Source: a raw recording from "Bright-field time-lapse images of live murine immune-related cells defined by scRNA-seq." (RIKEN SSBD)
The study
The depositors filmed single live mouse cells in bright field, isolated each with an automated cell picker, and profiled it by single-cell RNA sequencing, which gave its type. One set covers three cell lines (T cell, leukemia, hematopoietic progenitor); the other covers primary peripheral blood mononuclear cells (CD4+ T, CD8+ T and B cells).

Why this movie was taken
It is one of many single-cell recordings in a collection pairing live images with sequencing-defined type. It shows one primary mouse cell typed as CD4+ T. No treatment, stimulus or control is recorded; medium, temperature and substrate are unknown. Greyscale transmitted light, Nikon Ti2-E inverted microscope, 20x objective, one focal plane; brightness is optical contrast and depends on focus, not a reporter. 30 frames, 1 min apart, 0 to 29 min. The field is a 32 x 32 µm crop, enlarged 4x (bicubic) to 0.08 µm per pixel, with one fixed contrast and no frames dropped or averaged. The crop appears to be re-centred on the cell (inferred), so travel across the dish cannot be read. No scale bar or clock is visible in the two frames seen.

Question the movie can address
What do the cell's outline, size, internal texture and surroundings look like over 29 min, and do they change?

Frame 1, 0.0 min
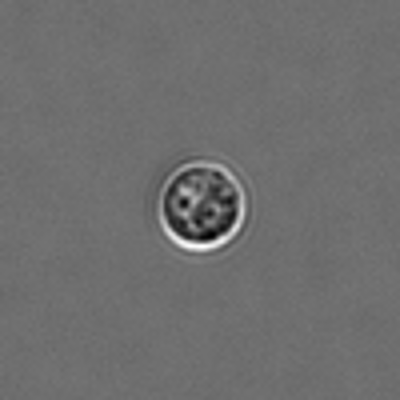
A CD4+ T cell circulates in blood as a small, mostly quiescent lymphocyte. Its nucleus nearly fills it, leaving a thin rim of cytoplasm with a few mitochondria and vesicles, all wrapped by a membrane held under tension by cortical actin. In other work, such cells stay round in suspension. They polarize, with a leading edge and a trailing uropod, when chemokines and adhesion ligands engage them, and over a day or so they enlarge into blasts after antigen-receptor stimulation. No stimulus is recorded here, so the movie asks what one isolated cell does on its own for half an hour, before its transcriptome is read.

At the start the cell is round and unpolarized, about 6 to 7 µm across, which fits a resting lymphocyte rather than a blast. Its edge is smooth and continuous apart from a slight flattening on one shoulder, with no lamellipodium, uropod or blebs, so the membrane appears intact and the cortex evenly tensed. Several dark spots and paler patches mottle the interior. Most probably reflect clumped heterochromatin, with some organelles above or below the nucleus, but unlabelled contrast depends on focus and cannot separate them. No neighbour touches the cell, so contact signals from other cells are unlikely at this moment.

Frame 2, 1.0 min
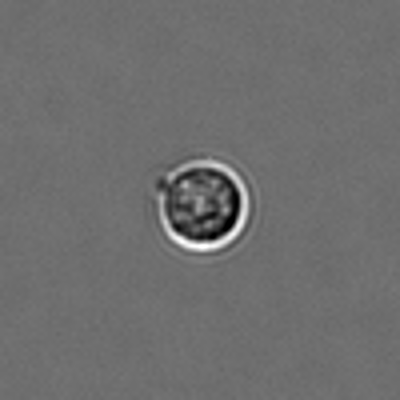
The T cell stays round and unpolarized, but over one minute it has probably turned over as a whole. The separate dark spots inside have given way to a different pattern of bars and patches, and the flattened shoulder has rounded out. Heterochromatin clumps usually shift only slightly in a minute, so a loosely held cell rolling to show another face explains this better than chromatin remodelling. Nuclear rotation, moving organelles or a small focus change could also contribute.

A dark body under 1 µm across now sits at the cell edge, interrupting the rim. It could be a small membrane protrusion or bleb, which actin or cortical pressure can produce within seconds, or a vesicle or particle stuck to the surface. Rolling could also have brought an existing one into profile. The cell has not clearly changed size, and the rest of its edge is smooth, so nothing suggests general blebbing or a leading edge. Whether this body grows, retracts or travels around the edge should help separate these readings.

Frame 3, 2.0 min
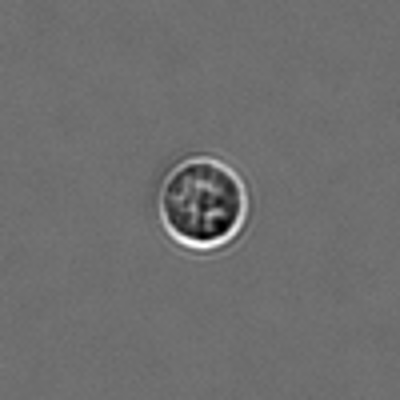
The T cell remains a closed, unpolarized sphere, and the small body on its surface is gone from the edge, where the membrane outline is again continuous. The internal mottling has also been replaced, with pale branching patches now separating dark clumps. A change of both surface and interior within a minute adds some support to the idea that this loosely held cell keeps rolling, which would carry the body above or below the cell.

A short-lived bleb remains possible: in other cells, cortical actin reassembles beneath a bleb and myosin pulls it back within about a minute or two. A particle that detached and left the focal plane would look the same, although none is visible nearby. Either way, the body did not grow into a leading edge or start wider blebbing. The unchanged diameter argues against marked swelling or shrinkage, so the cell still looks intact and resting.

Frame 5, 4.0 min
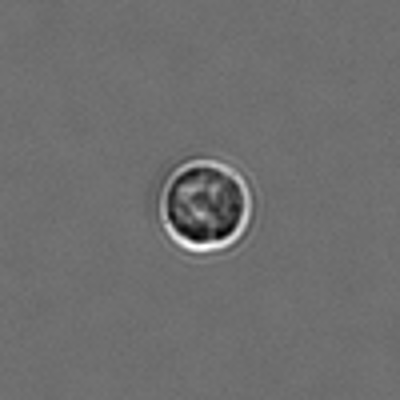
The T cell still holds a closed, unpolarized sphere, but its interior changed unevenly. From 2 to 3 minutes the dark clumps beside the centre and near the lower edge stayed roughly in place while the texture around them became finer. By 4 minutes a dark centre within pale patches had replaced that layout. The cell therefore probably turns in fits, not continuously as my last note implied, although organelle movement or a focus change could contribute.

A small notch in the rim appears at 3 minutes, and one lies about 1 µm farther along the edge at 4 minutes, with a fainter one near the opposite side. If the first two are the same structure, it moved with a turning surface; the separate alternative is new membrane folds forming. T cells carry microvilli, but single ones are too thin to resolve here, so a fold, a cluster or an attached particle is likelier. With diameter steady and no bleb or leading edge growing, nothing suggests activation or injury.

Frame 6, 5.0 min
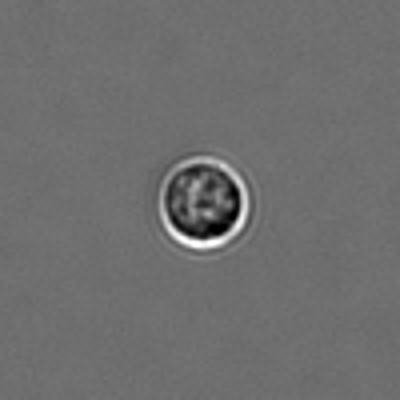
The T cell stays round and unpolarized, and its interior is partly recognizable again. The pale band and dark clumps at 5 minutes match the 3-minute layout turned by about 70° in the plane of view, although the 4-minute pattern fits neither as well. Mottling that fades for a minute and returns turned is best explained by the nucleus and its surrounding organelles moving as one body, with a brief tilt or focus change between. Chromatin remodelling would not be expected to restore the layout. Whether the whole cell turned or only the nucleus within it is less clear.

The surface adds a constraint. The notch on one side has gone, while the break in the rim near the faint opposite notch lies about 1 µm farther round, in the same sense as the interior. Taken with the first notch's earlier shift, the surface marks account for only about half the interior's turn. The cell may also have tilted, the nucleus may have turned further than the surface, or the marks may be folds or particles that came and went. The dense margin along the lower flank lies where the cell looked darkest in the earlier frames too, so some of it may be shading. One shoulder is again slightly flat, a mild shape change that the cortex appears to accommodate. Diameter is unchanged, and no protrusion grows.

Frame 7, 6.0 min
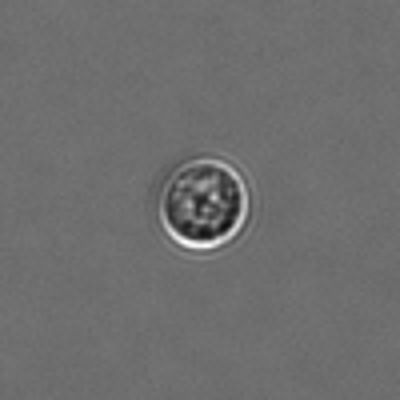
The T cell has become slightly oval while staying closed and without a front or rear. The shoulder that was flat has rounded, while the opposite upper shoulder and the flank diagonally across from it are now flatter. Cortical actomyosin may be shifting its tension unevenly around the cell, or a cell that was never perfectly spherical may have tilted to show another profile. The long axis exceeds the short one only modestly, and neither end extends a protrusion, so this is not yet polarization.

Inside, a dark centre with a pale patch beneath it persists, but the pale vertical band is gone and the dense lower margin has split into separate clumps. Part of the nucleus may therefore have stayed in view during a smaller turn. The finer texture and thinner rim could also mean a slight focus change, so this is not good evidence of chromatin opening. The break in the rim is no longer distinct, which fits a transient fold or one turned out of profile.

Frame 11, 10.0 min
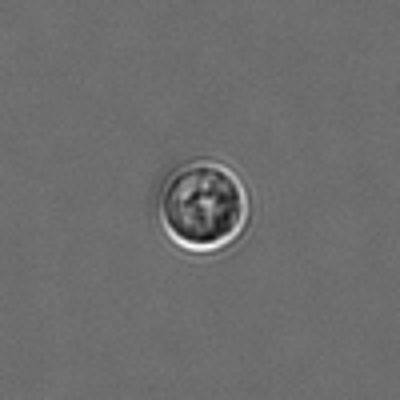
The T cell repeatedly departs from round and returns, with no net polarization. It is nearly circular at 7 minutes, flattens at 8 along the same upper shoulder and opposite lower flank as at 6, then rounds by 9 and stays round at 10. The oval outline at 6 minutes was therefore not an early step toward a front and rear. Cortical tension could be fluctuating and pulling the surface round again, or a slightly aspherical cell could be tilting; the repeated orientation does not decide between them.

The interior changes at every minute, ending with a dark arch over a pale wedge, so no nuclear landmark can be followed confidently. Tumbling still fits best, and it need not be active. Thermal motion could turn a free cell this size tens of degrees per minute in a watery medium, although surface contact would slow it. Steady diameter and a closed edge still suggest an intact resting lymphocyte.

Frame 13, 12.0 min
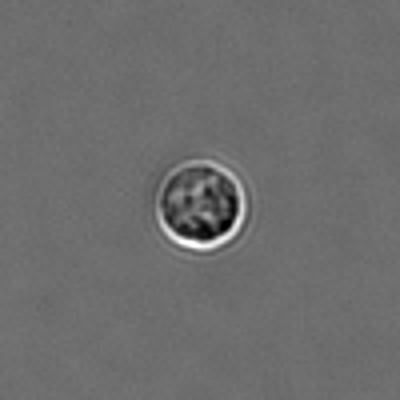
The T cell keeps a stable size and a closed edge, but its surface becomes slightly uneven. It is nearly circular at 10 and 11 minutes. By 12 minutes the upper shoulder and lower flank on one side are flatter, and the lower edge between them has a shallow undulation. Local changes in cortical tension or a membrane fold could produce this, as could a tilt bringing an existing irregularity into profile. Nothing extends outward, so it is neither a bleb nor a leading edge.

The centre is rearranged at each step, as before, yet a dense margin stays along the lower side and by 12 minutes darkens and spreads up one flank. A freely tumbling cell should carry such a mass away. Instead, the lower side has been brightest at the rim and darker inside at every minute so far, even when the texture turned, so much of this shading is probably fixed by oblique or uneven illumination. The local deepening at 12 minutes could reflect organelles or chromatin turning into view, or focus, and does not establish chromatin condensation.

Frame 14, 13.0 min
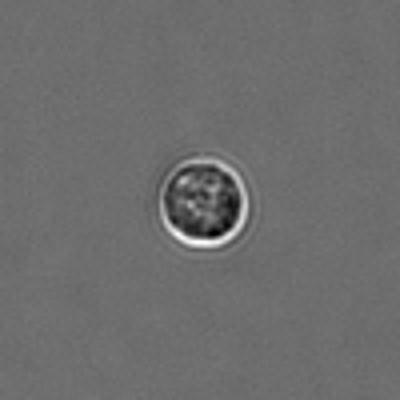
The T cell has smoothed the undulation along its lower edge within a minute, leaving that edge slightly flat. The upper shoulder keeps a mild angle. Cortical tension may have pulled a shallow fold flat, or a small tilt may have taken it out of profile. The cell's diameter is unchanged and its edge is closed, so the unevenness at 12 minutes did not lead to a bleb or protrusion.

Inside, the dense mass has shrunk to a small clump near the lower edge and a weaker band along the flank, while finer pale spots and dark grains fill the centre. This quick reversal weighs against the start of lasting chromatin condensation, as in a dying cell, which would be expected to persist. Nuclear clumps or organelles probably turned out of view, with focus possibly contributing. The rim remains strongest along the bottom, so uneven illumination may explain the shading left there, but not the mass's rapid loss.

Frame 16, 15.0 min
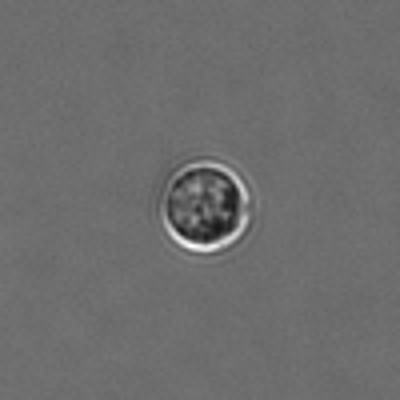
The T cell stays unpolarized and steady in size, but by 15 minutes a local structure interrupts its rim along one flank. A small membrane fold, a short bleb or an attached vesicle or particle could each do this by disturbing the bright optical edge. A membrane tear is unlikely, because the cell neither swells nor loses its internal contrast. At 14 minutes the same flank was continuous, with only a faint nick at the top of the cell. Linking the two would require roughly a quarter turn within a minute, possible for a free cell but unproven, so a new fold or another tilt fits equally well.

The interior becomes paler and more branched at 14 minutes, then the dense shading returns to the same flank and lower side. That repeated location weakens my 13-minute reading that nuclear clumps simply turned out of view. Uneven illumination combined with small focus changes, or rocking about a preferred orientation, now seems comparably likely. The reversibility still argues against lasting chromatin condensation.

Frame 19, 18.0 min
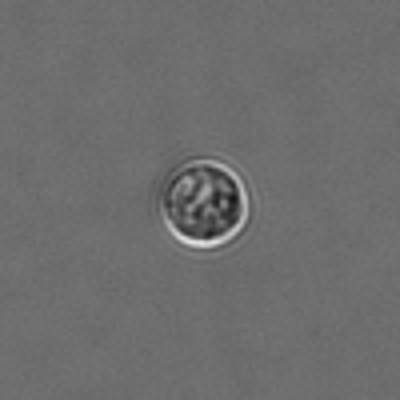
The T cell nearly stops turning for a minute and then turns again. Between 15 and 16 minutes its mottled interior gave way to pale branches, including an oblique band. That layout is almost unmoved at 17 minutes, and at 18 it returns turned by about 30° in the plane of view: the band is steeper and the pale spot beside the dark flank has swung round with it. Chromatin clumps and nearby organelles therefore kept their arrangement while moving together. This is the movie's clearest evidence so far that a turning cell or nucleus, not remodelling, changes the mottling. A 30° step is within what thermal rotation could give a free cell this size in a minute, so neither active turning nor contact with the dish is needed to explain the pause.

The break in the rim closes by 16 minutes, when a smaller nick lies farther down the same side. It could be the same fold or particle carried by a turn, or a new one. It is gone by 17 minutes, leaving that lower flank flattened, and the flank is rounder by 18. The dense clump there darkens at 17 minutes, then weakens, again arguing against lasting condensation. With size steady and no protrusion growing, the cell remains unpolarized and looks intact.

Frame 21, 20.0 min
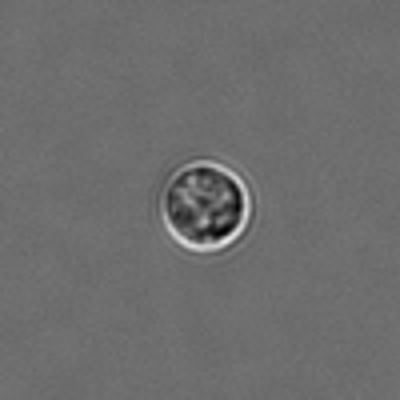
The T cell has probably tilted or turned further, because the pale oblique band followed through 18 minutes is lost by 19, and by 20 a branching pale pattern surrounds a dark centre. The dense material on the flank deepens at 19 minutes, then at 20 forms a thin crescent and a separate heavy clump closer to the bottom. A turn of a few tens of degrees could carry chromatin clumps or organelles that way, though their identity is uncertain and no layout can be matched across these minutes.

The lower flank as a whole is no darker relative to the opposite side than usual, so this clump looks like local structure and not the fixed illumination shading alone. The rim brightens all the way round at 20 minutes while keeping its usual stronger side, which suggests a small focus change. That could sharpen the clump and could account for the slightly larger outline, about 0.1 to 0.2 µm wider and too small to call swelling.

The lower flank flattens at 19 minutes and is rounder by 20, while the upper shoulder becomes flatter. No protrusion grows, so the cell remains unpolarized and apparently intact.

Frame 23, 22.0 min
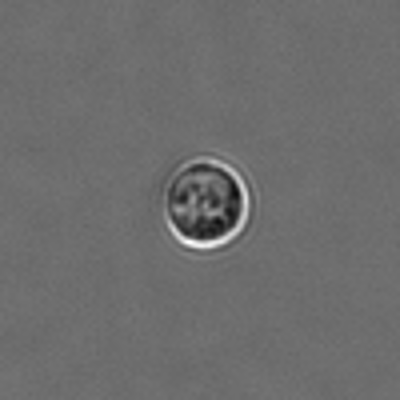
The T cell stays intact and unpolarized while its optical appearance swings widely. At 21 minutes the rim fades along one upper flank, the texture becomes finer and the outline looks slightly smaller, but by 22 minutes most of the rim has returned. A membrane that lost its integrity would not be expected to recover its edge so neatly with no swelling or loss of internal contrast, so a focus change with uneven illumination is likelier. A settled lymphocyte's weight should limit thermal bobbing to well under a micrometre, so the focal plane probably shifted more than the cell rose.

The heavy clump breaks up by 21 minutes, and by 22 a dark arch tops a pale branched centre. Turning could have carried the clump out of view. Dense shading again favours the same flank and lower side, as fixed illumination would make it. The lower flank is again somewhat flat at 22 minutes, without any protrusion.

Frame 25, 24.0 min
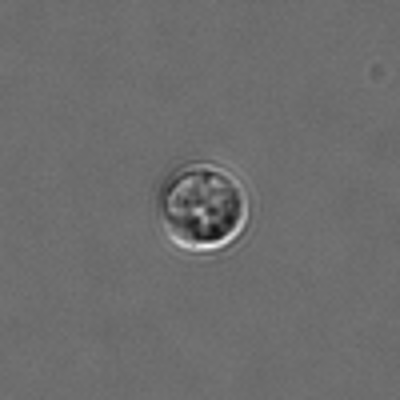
The T cell briefly carried, or was touched by, a small body at its lower flank, then returned to a closed, unpolarized outline. At 23 minutes a dark body under 1 µm across interrupts the rim, with a faint streak trailing about 1 µm outward; by 24 minutes only a small nick remains nearby. A thin protrusion or membrane tether could appear and retract this quickly, and other lymphocytes in this collection show similar short-lived points. A particle brushing the surface is the other reading. At 24 minutes a faint, out-of-focus speck lies about 18 µm from the cell, the first free body seen around it, so particles can enter its surroundings. For this to be the same body, it would have had to travel about 22 µm in a minute, roughly twice the typical Brownian distance for a micrometre-sized particle, so the link is weak and the two readings stay open.

By 24 minutes a smooth grey wedge separates the dark interior from the lower flank. It may be cytoplasm beside an off-centre nucleus turned into view, or a shallow bleb. The rim also fades on the upper flank, so focus probably contributes. Size is steady.

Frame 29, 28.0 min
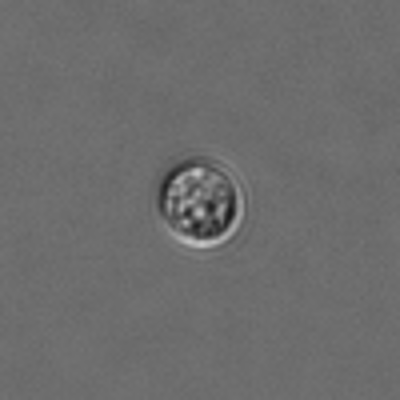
The T cell continues to turn and shift in focus without polarizing or growing. The smooth wedge seen at 24 minutes is gone by 25, and the lower flank is flatter there, with dark material close to the rim. A shallow bleb pulled back by cortical actomyosin would look like this, but so would an off-centre nucleus turning. The second gains some support: the 26-minute mottling matches that of 24 minutes turned by about 40°, in the sense opposite to the 16 to 18 minute turn, as random rotation would allow. At 25 minutes neither layout is evident and the rim is stronger, so focus probably differed then.

From 26 to 28 minutes the rim fades along the upper flank, a dark edge deepens there and the texture becomes finer. Focus with uneven illumination probably explains this better than chromatin reorganizing. A nick reappears near the bottom at 27 minutes, almost where one sat at 24, and is gone by 28, so a fold or particle remains possible.

The free speck moves about 3 µm per minute relative to the cell and is close to the edge of the field at 26 minutes, so it probably left the field by 27.

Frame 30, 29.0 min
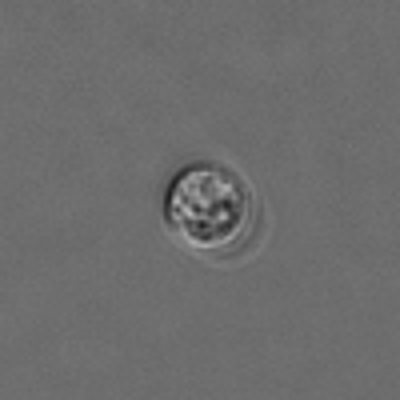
The T cell shows its largest change around the edge in the last frame, probably a broad translucent extension of its surface. A faint pale arc with a greyer band inside it bows out from the lower flank, reaching about 2.4 µm beyond the dense body and curving back toward it at both ends. The arc is nearly as broad as the cell. It may be a thin-walled bleb, which forms when membrane detaches from the actin cortex and fluid with few organelles fills the gap. Blebs of other cells are typically pulled back over 1 to 2 minutes [PMC4632591], or can enlarge as a cell is injured. A thin spread lamella would also leave the dense body round, so it remains possible.

Focus clearly contributes: the lower rim weakens and splits, while the dark opposite edge stays as strong as a minute ago. It explains the arc less well. Another T cell in this collection shows such a dark edge with no separate outer arc, whereas other lymphocytes put out smooth translucent bulges or skirts and lose them within minutes. The arc also lies well beyond the fine diffraction ring seen earlier. A purely optical origin cannot be excluded from one frame.

The dense body stays round and similar in size, with its mottling rearranged but retained. The cell was apparently intact and unpolarized through 28 minutes; with no later frame, that cannot be confidently extended to 29.

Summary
A resting CD4+ T cell is a small sphere, largely filled by its nucleus and held round by tension in its actin cortex. Without polarizing cues, that tension should smooth out small disturbances. For 28 minutes this cell behaved accordingly: it stayed about 6 to 7 µm across, closed and unpolarized. It flattened mildly at 6, 8, 12 and 22 minutes, by no more than about 8 percent, rounding again after the early episodes. Small notches or bodies appeared at its edge at 1, 3 to 5, 14 to 16, 23 to 24 and 27 minutes and did not grow.

The interior mottling usually changed within a minute, but three times an earlier layout could be recognized after a turn: about 70° from 3 to 5 minutes, 30° from 16 to 18 (nearly all of it after 17), and 40° the other way from 24 to 26. Chromatin clumps and organelles therefore moved together as a body, with no lasting sense of rotation. Focus also shifted, notably at 9, 14, 21, 24 and from 26 onward, and the rim stayed strongest on one side until the last minutes, a mark of uneven illumination. At 29 minutes a faint arc appeared about 2.4 µm beyond the lower flank while the dense body kept its size and mottled texture. This is probably a broad bleb or thin extension, though an optical effect is not excluded.

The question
The movie answers this partly. Outline and size are clear: the cell is nearly round, with a continuous edge apart from brief notches and no lasting enlargement or front and rear, as 0, 5, 13 and 20 minutes show. At 29 minutes the outer boundary is ambiguous. Texture plainly changes, from separate dark spots at 0 to clumps and pale patches at 5 and a branched pattern at 20. The recurring layouts show that turning accounts for part of this; for the remaining minutes one focal plane cannot separate turning from organelle movement, chromatin change or focus. The surroundings stay largely empty: no other cell touches this one, and only a free speck passed at 24 to 26 minutes. Travel cannot be read from a re-centred crop.

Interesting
1. The T cell may have formed a broad bleb or thin extension at 29 minutes, from local detachment of membrane from cortex, spreading or early injury. Confidence is low to moderate: the arc stands apart from the cell's usual diffraction ring, and other lymphocytes in the collection make transient translucent bulges, but the rim weakened at the same time. Longer filming with focal stacks, a membrane dye and a viability dye would separate a bleb from a lamella or defocus and show whether it retracts.

2. The interior turns as a body by tens of degrees within a minute or two, in either sense, about as much as thermal rotation of a free cell this size would give. Confidence is good that turning occurs, moderate that the whole cell turns and not only the nucleus, and low for its cause. Fast three-dimensional imaging of a nuclear dye with surface-bound beads would distinguish cell turning from nuclear rotation; fixed cells would show how much is thermal.

3. Small bodies briefly mark the edge, most clearly at 1 and 23 minutes. They could be folds, short blebs, tethers or passing particles. Confidence is moderate that something was there and low about which. A membrane label at several frames per second, with and without actin or myosin inhibitors, would discriminate.

